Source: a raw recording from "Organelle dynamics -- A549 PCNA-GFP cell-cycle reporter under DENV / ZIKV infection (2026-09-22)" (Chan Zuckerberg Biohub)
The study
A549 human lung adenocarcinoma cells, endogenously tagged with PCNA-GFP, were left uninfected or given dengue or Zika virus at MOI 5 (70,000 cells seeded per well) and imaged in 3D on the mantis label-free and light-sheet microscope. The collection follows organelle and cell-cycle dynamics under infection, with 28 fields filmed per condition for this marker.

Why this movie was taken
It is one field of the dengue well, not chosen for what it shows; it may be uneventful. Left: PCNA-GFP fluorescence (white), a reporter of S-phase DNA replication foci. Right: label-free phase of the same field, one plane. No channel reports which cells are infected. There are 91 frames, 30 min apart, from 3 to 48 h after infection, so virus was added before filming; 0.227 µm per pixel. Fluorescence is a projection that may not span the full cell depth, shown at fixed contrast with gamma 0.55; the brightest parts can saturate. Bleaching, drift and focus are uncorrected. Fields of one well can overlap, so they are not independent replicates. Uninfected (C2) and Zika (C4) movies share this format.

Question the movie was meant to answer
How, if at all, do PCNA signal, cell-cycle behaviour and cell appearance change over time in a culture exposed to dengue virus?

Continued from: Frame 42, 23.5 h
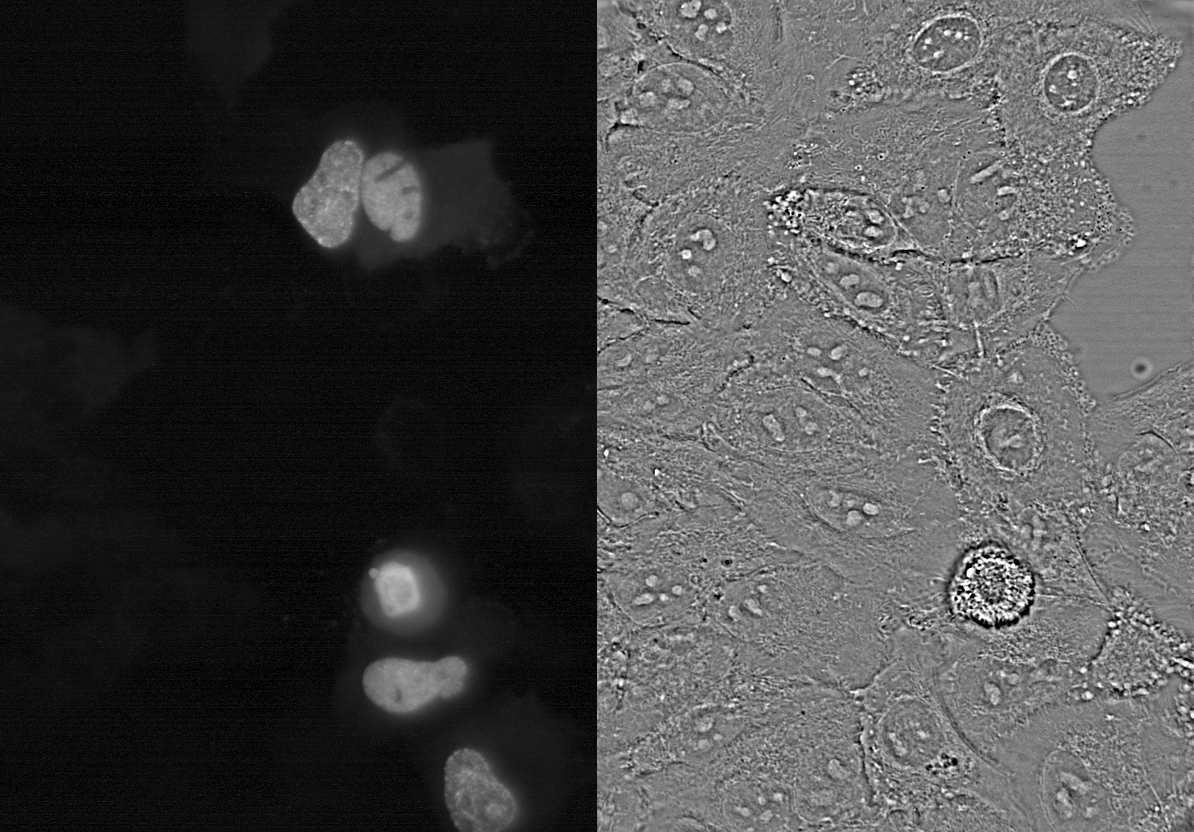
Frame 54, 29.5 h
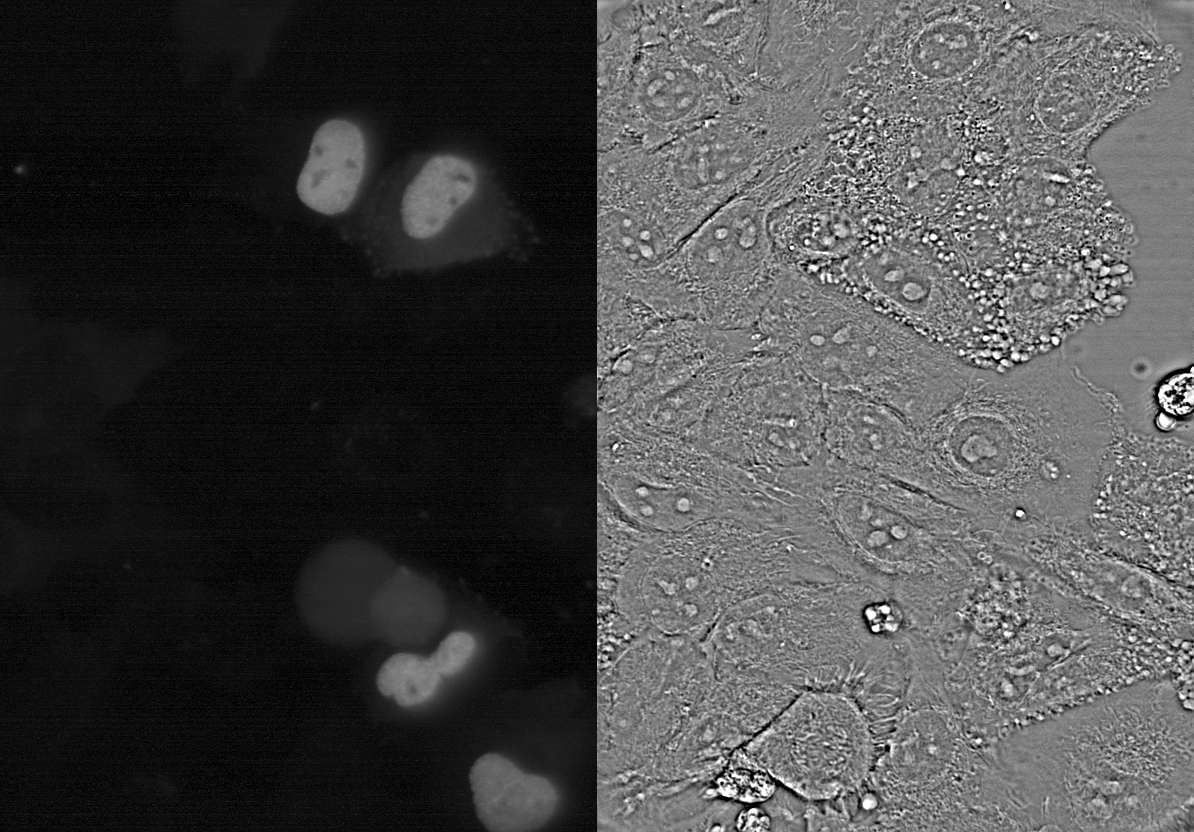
The dying PCNA-positive cell has moved from condensation to ballooning. Its nucleus stays compact and bright at 24.5 h, but by 25.5 h PCNA fills the cell, so the nuclear barrier has probably failed. From about 26.5 h the cell swells into smooth, dimming blisters, fitting secondary necrosis after apoptosis, although primary lytic death is not excluded. The remaining PCNA shows that the blisters still hold protein.

The left cell of the pair keeps foci to 27 h and is smooth by 27.5 h, so its S phase lasted about 17 h, more than twice the 7.2 h average in HeLa cells [PMC3447815]. This could reflect replication stress, but its cause is unknown. The lower bottom sister looks smooth from 25.5 to 27.5 h, yet foci return at 28–28.5 h and fade again by 29.5 h. Either the projection missed its foci or replication paused; it had probably not reached G2 until then. The upper sister's nucleus narrows again to a dumbbell without PCNA dispersing, so this is interphase deformation, not mitosis.

Cells at the free edge, including the labelled pair, progressively fill with refractile vesicles or surface blebs; uninfected fields contain similar cells, so this is not specific to virus. More rounded, probably dying cells appear, while unlabelled cells that rounded at 25 and 26.5 h each probably became two within an hour.

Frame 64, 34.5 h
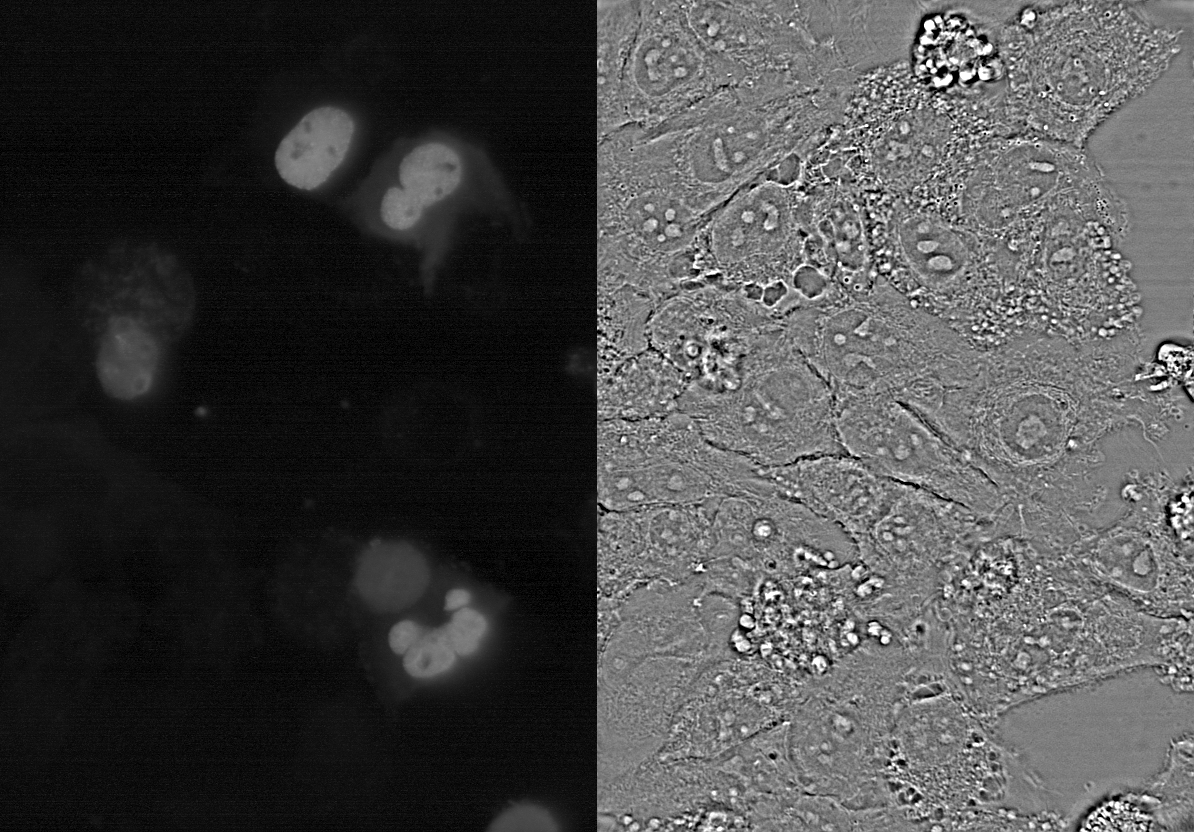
Cell death is now spreading while other cells still divide. The lower bottom sister, whose PCNA had been smooth since only about 29.5 h, abruptly shrinks and blebs by 31 h with PCNA still concentrated in its compact nucleus, then breaks into vesicles by 32 h. This resembles apoptosis soon after S phase, not mitosis. A vesicle-filled cell at the upper free edge contracts from 33 h into a blebbed ball, and blebbing bodies appear among the lower cells by 34.5 h.

The surviving upper sister's nucleus progresses from a dumbbell to several lobes, and the right cell of the pair develops a deepening cleft from 31 h. Both retain nuclear PCNA, so the envelopes probably remain closed while cytoskeletal forces or a weakened lamina deform them. The left nucleus stays oval and smooth.

Mitosis continues around them. A cell at the left shows a chromosome plate at 31.5 h and is apparently two by 32 h; a central cell rounds at 33 h and splits by 33.5 h; and a cell with faint PCNA rounds at 33 h with the signal dispersed throughout it, then lies flat as two cells by 33.5 h. A far brighter PCNA-positive body lies over that last site from 34 h. Its signal greatly exceeds that of the cells beneath, so it is probably a dead labelled cell that settled there. Dengue remains a possible, unproven cause of the deaths.

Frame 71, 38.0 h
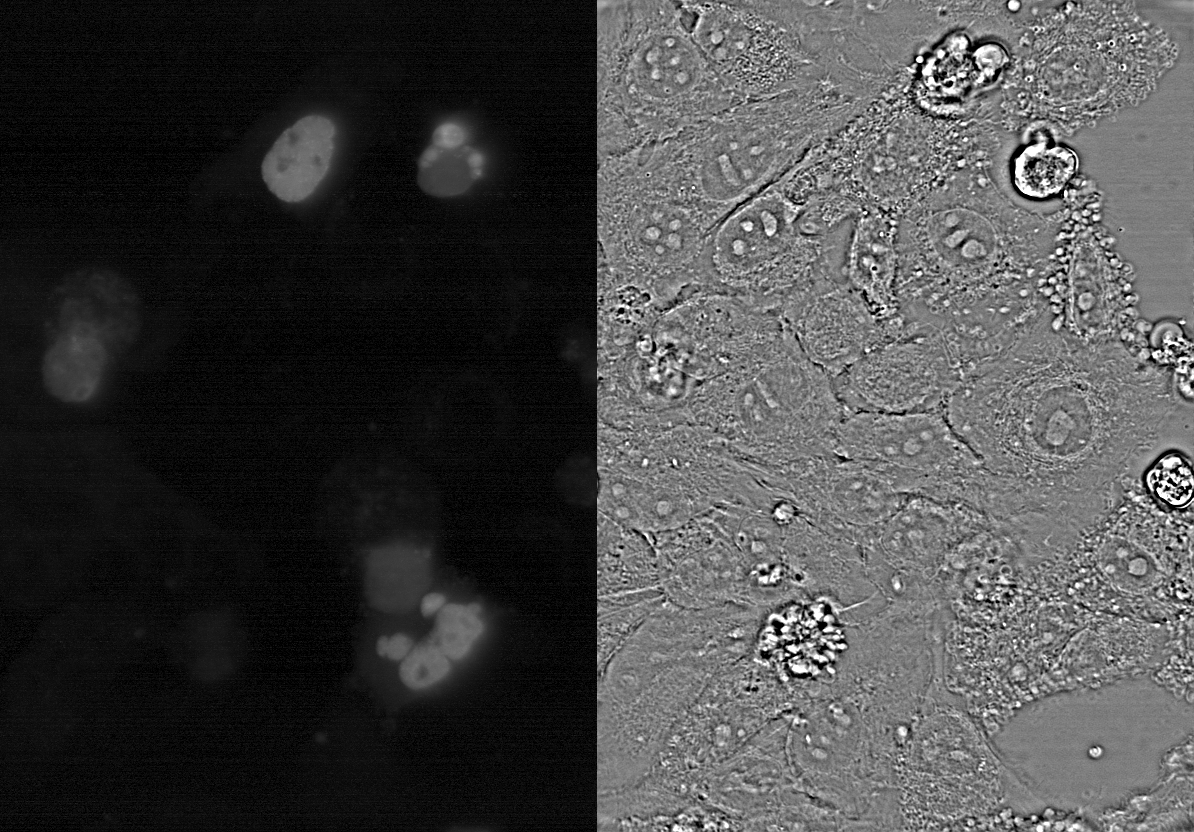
The right cell of the PCNA-labelled pair has died, most likely by apoptosis. It is still spread at 36 h, its cleft nucleus nearly unchanged, but by 36.5 h it is a blebbed ball, so the collapse took no more than one frame interval. PCNA now sits in several compact bright bodies against a dimmer mass, probably condensed nuclear fragments beside cytoplasm. Those bodies argue against mitosis, which would have dispersed PCNA. As in the large cell, nuclear deformation preceded death. Yet the upper bottom sister survives with a nucleus now divided into deep lobes, the smallest of which look detached, so deformation may mark stress without fixing the outcome.

The left cell remains smooth about 10 h after losing its foci, far beyond the 2–2.5 h G2 seen earlier, which suggests G2 delay or arrest.

An unlabelled central cell contracts onto retraction fibres at 37 h; two flat cells lie there by 38 h, so it probably divided. Large vacuoles or intercellular spaces disappear, and vesicles thin out in some survivors, so these changes are partly reversible. Infection remains unproven as the cause.

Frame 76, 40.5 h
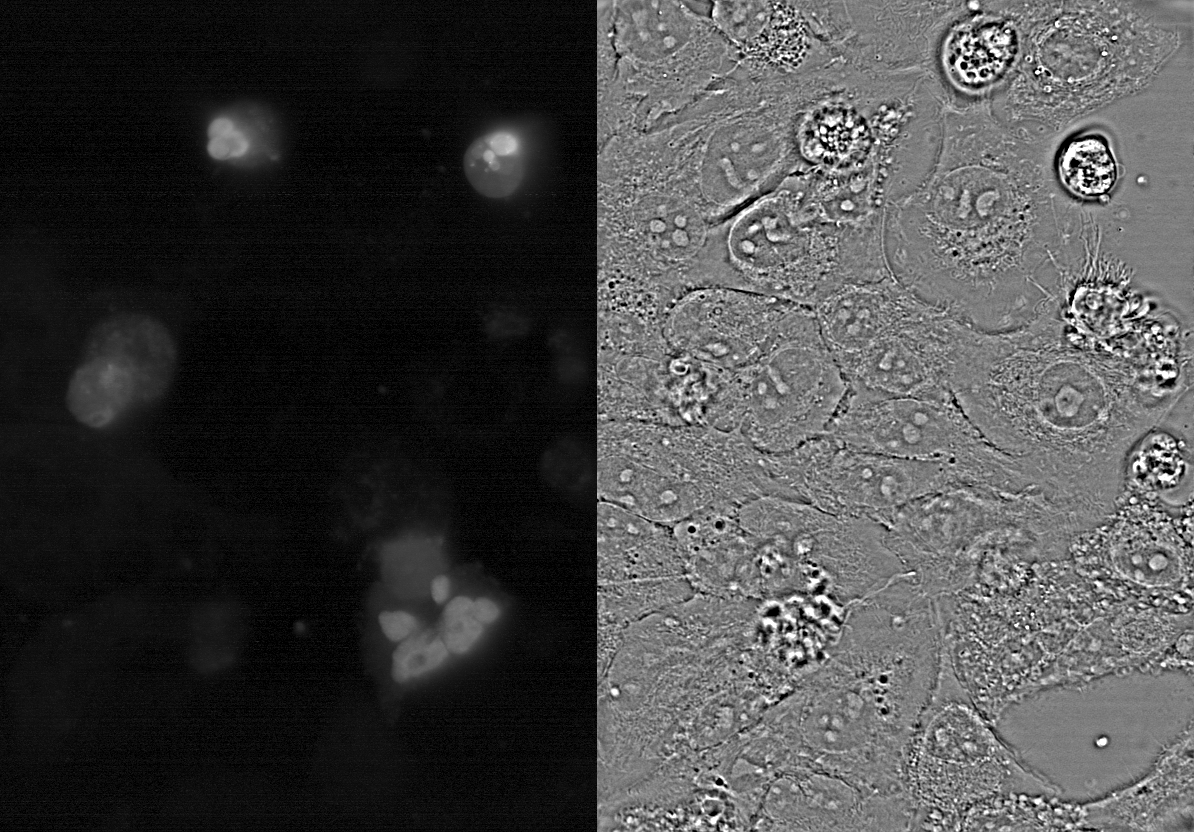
The left cell of the PCNA-labelled pair has died, probably by apoptosis and without entering mitosis, about 11 h after its S-phase foci disappeared. Its nucleus was still oval at 38.5 h, with only a shallow notch. By 39 h it had shrunk and lost its nucleolar gaps as the cell pulled back onto retraction fibres and blebbed, and by 39.5 h PCNA sat in several unequal round bodies. Two are large enough to suggest a division, but PCNA stays concentrated in them, and they then cluster together. Caspase cleavage of lamins and activation of ROCK1 probably drive this breakup and contraction, as known in other apoptotic cells. Because this nucleus was indented at times but never deeply lobed, severe deformation is not a required precursor of death.

The bottom sister still survives, with nuclear PCNA divided among distinct lobes. A vesicle-filled cell at the free edge also collapses into a blebbed mass by 40 h. No clear new division appears, but the interval is short, and infection remains unproven as the cause.

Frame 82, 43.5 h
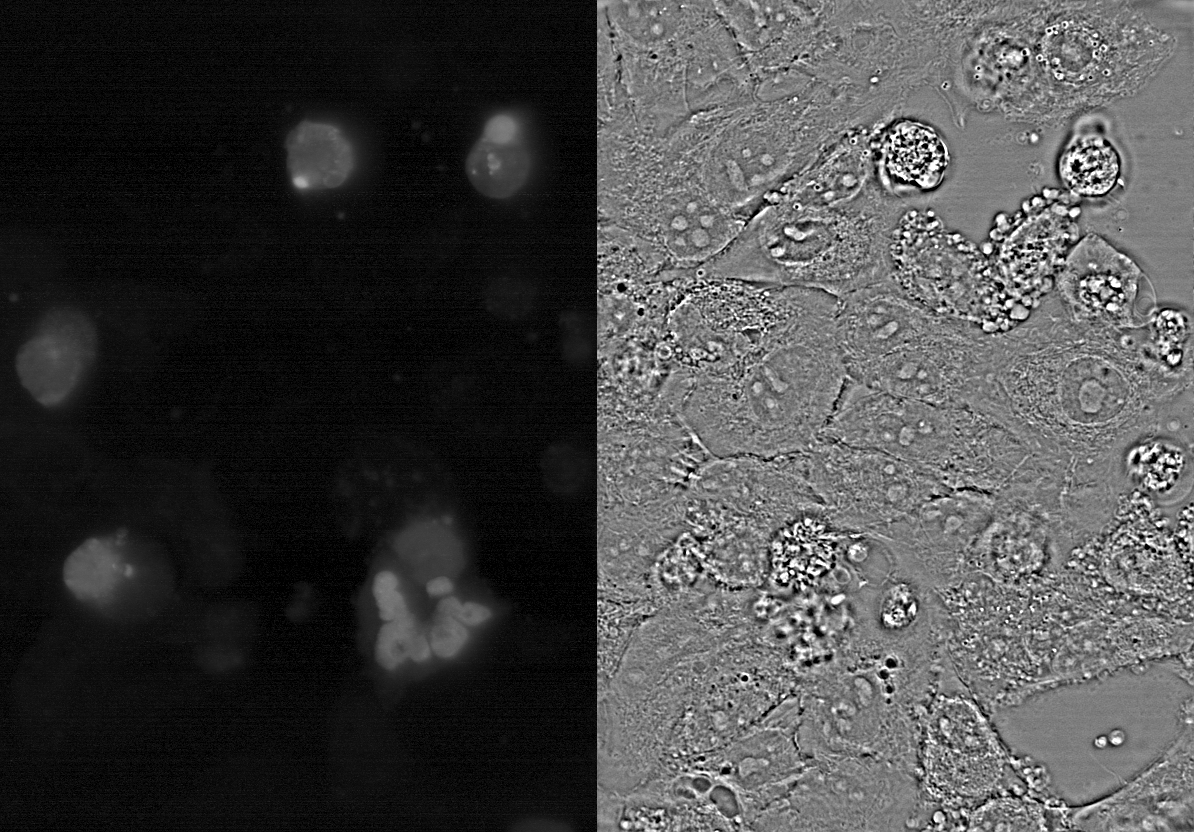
The labelled cell that died at 39 h is now losing its nuclear compartment, while neighbouring cells still divide. Its clustered condensed bodies shrink by 41 h within a brightening surround. By 41.5 h PCNA fills the blebbed cell, leaving one bright body at the edge. The fragments' envelopes have probably failed, releasing soluble PCNA while the plasma membrane still holds protein. The first-dead partner has pushed PCNA into a smooth blister, suggesting slower progress toward secondary necrosis.

The large unlabelled cell near the free edge contracts at 41 h, becomes two blebbing bodies by 41.5 h, then spreads, so division is more likely than death. A faintly labelled cell at the left is in metaphase at 41.5 h: it is round, PCNA fills it except for a dark band, and phase shows the chromosome plate in the same place. By 42 h two flat cells with blebbing margins lie there, so it completed division within half an hour.

Part of the vesicle-filled edge cell that collapsed at 40 h has re-spread, so that contraction was not simply death. A labelled blebbed body appearing at lower left by 42.5 h is far brighter than the cells beneath and probably settled there. The bottom sister survives, still lobed. Infection remains unproven as the cause.

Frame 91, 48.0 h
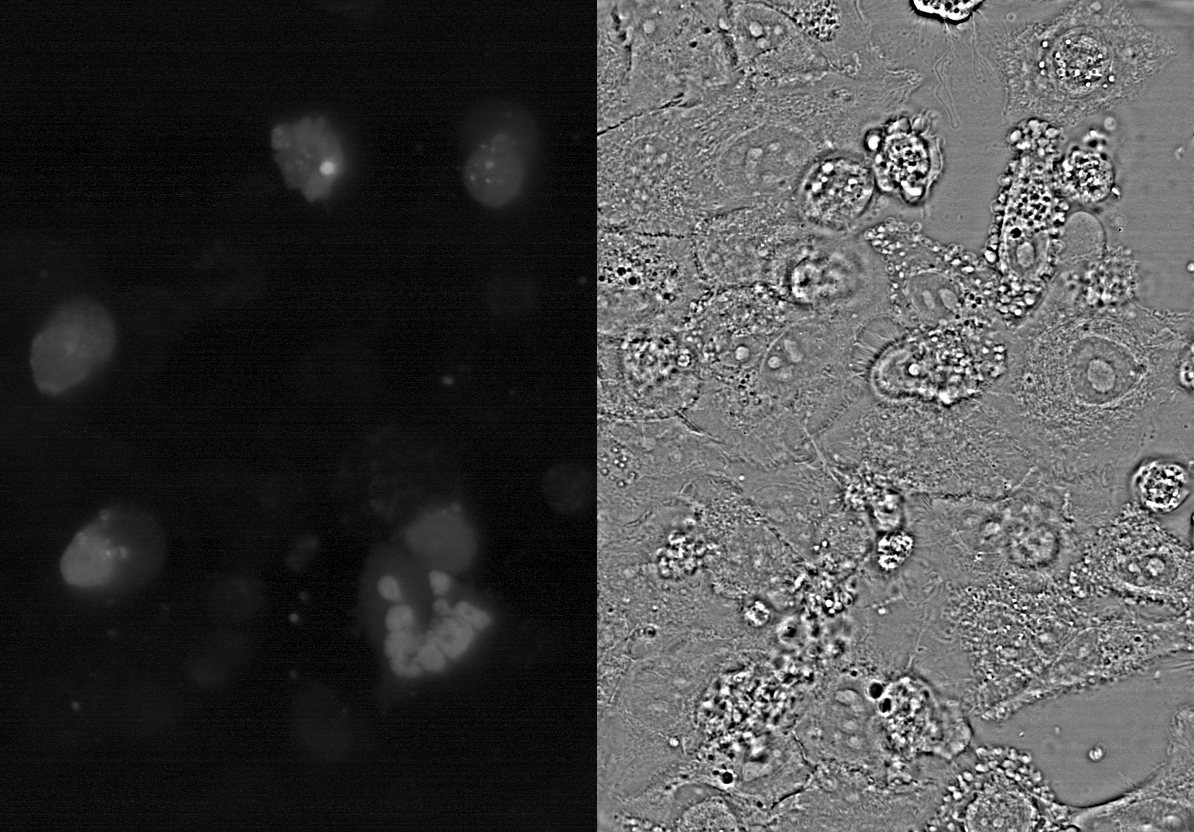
Contraction and death dominate the last hours, although many cells stay flat with clear nucleoli. An unlabelled cell bordering the lower gap collapses into a blebbed ball by 44 h. A central cell pulls onto retraction fibres at 45 h, is compact by 45.5 h and a small blebbed remnant by 48 h, so death is likelier than division. Two adjacent cells also contract by 45.5–46 h and stay compact, with unclear outcomes. The vesicle-filled edge cells remain attached, so vesiculation does not predict prompt death.

Division has not stopped. A flat cell at the left contracts at 46.5 h with what looks like a chromosome plate, flattens by 47 h and is probably two cells by 48 h.

The surviving bottom sister remains spread while its nucleus separates further into bead-like lobes that retain PCNA, so their envelopes probably remain sealed. The first-dead partner loses its PCNA-filled blister by 45 h and dims, probably through leakage. The two compact PCNA-positive bodies at the left persist almost unchanged; both appeared abruptly over flat cells and are probably settled dead cells, not arrested mitoses.

No new replication foci appear in the few labelled cells left. Infection, phototoxicity and culture stress cannot be separated cell by cell.

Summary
PCNA, the clamp that tethers polymerases to DNA, forms foci during replication and spreads through the cell at mitosis. At first the cells migrated and cycled. The bottom-edge cell was replicating until 7.5 h, in G2 from 8 h, in metaphase at 10.5 h and divided by 11 h. Its daughters rebuilt nuclei by 13 h and re-entered S phase at 14.5 h and about 15.5–16 h. In the labelled pair, the left cell entered S phase at 10 h and the right at 17 h; the left kept foci until 27 h.

Death followed. The large cell, which never showed foci, collapsed at 23 h, the lower sister at 31 h, the right pair cell by 36.5 h and the left at 39 h. PCNA stayed in shrinking or fragmenting nuclei, which fits apoptosis rather than mitosis; later leakage and ballooning fit secondary necrosis. The upper sister survived with a multilobed nucleus. Unlabelled and faintly labelled cells kept dividing, clearly to 42 h and probably to 46.5–48 h, while contraction and death became common.

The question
This movie answers the question partly. New S-phase entries are seen at 10, 14.5, 15.5–16 and 17 h, and foci persist to 28–29 h; no later entry is evident among the few labelled cells. Divisions recur from 3 to 42 h, so there is no culture-wide block. Labelled cells die from 23 h, and by 48 h the area of bright PCNA signal is about 30% of its starting value. In two other fields of the dengue well it fell to about 25% and 60%, with dying cells in both. In three uninfected fields, given the same imaging format, it held steady or rose up to nearly threefold, and labelled cells still showed foci or divided late; dead cells were few. So light alone is an unlikely explanation, and the loss goes with the dengue well. But that is one well per condition, fields can overlap, and no marker shows which cells are infected. Vesicle-filled cells and lobed nuclei also occur without virus, and PCNA dims in an uninfected field, so none of these is a dengue signature.

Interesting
1. The left pair cell replicated for about 17 h, against 7.2 h on average in HeLa cells [PMC3447815], then died roughly 11 h later without mitosis. This may be replication stress followed by G2 arrest. Timing is fairly secure, cause is not. Test with γH2AX, cyclin B1, EdU and viral antigen staining, against matched uninfected cells.

2. Sisters born together at 11 h diverged. The upper replicated for about 8 h and survived with bead-like nuclear lobes that kept their PCNA; the lower still showed foci 12–13 h after starting and died at 31 h, soon after they faded. Foci vanished and returned in the lower nucleus, so its S-phase length is less certain. Unequal infection, damage or chance could explain it. Test with full-depth imaging, lamin and NLS reporters, and viral antigen staining of sister pairs.

3. Four of five closely followed brightly labelled cells died, and none clearly divided after 11 h, while unlabelled and faintly labelled neighbours did. Brightly labelled cells in uninfected fields did divide late, so reporter expression alone is a poor explanation; infection combined with light or expression, or chance, could contribute. Confidence is low because numbers are tiny. Test by tracking labelled and unlabelled cells across all fields, varying light dose with and without virus.

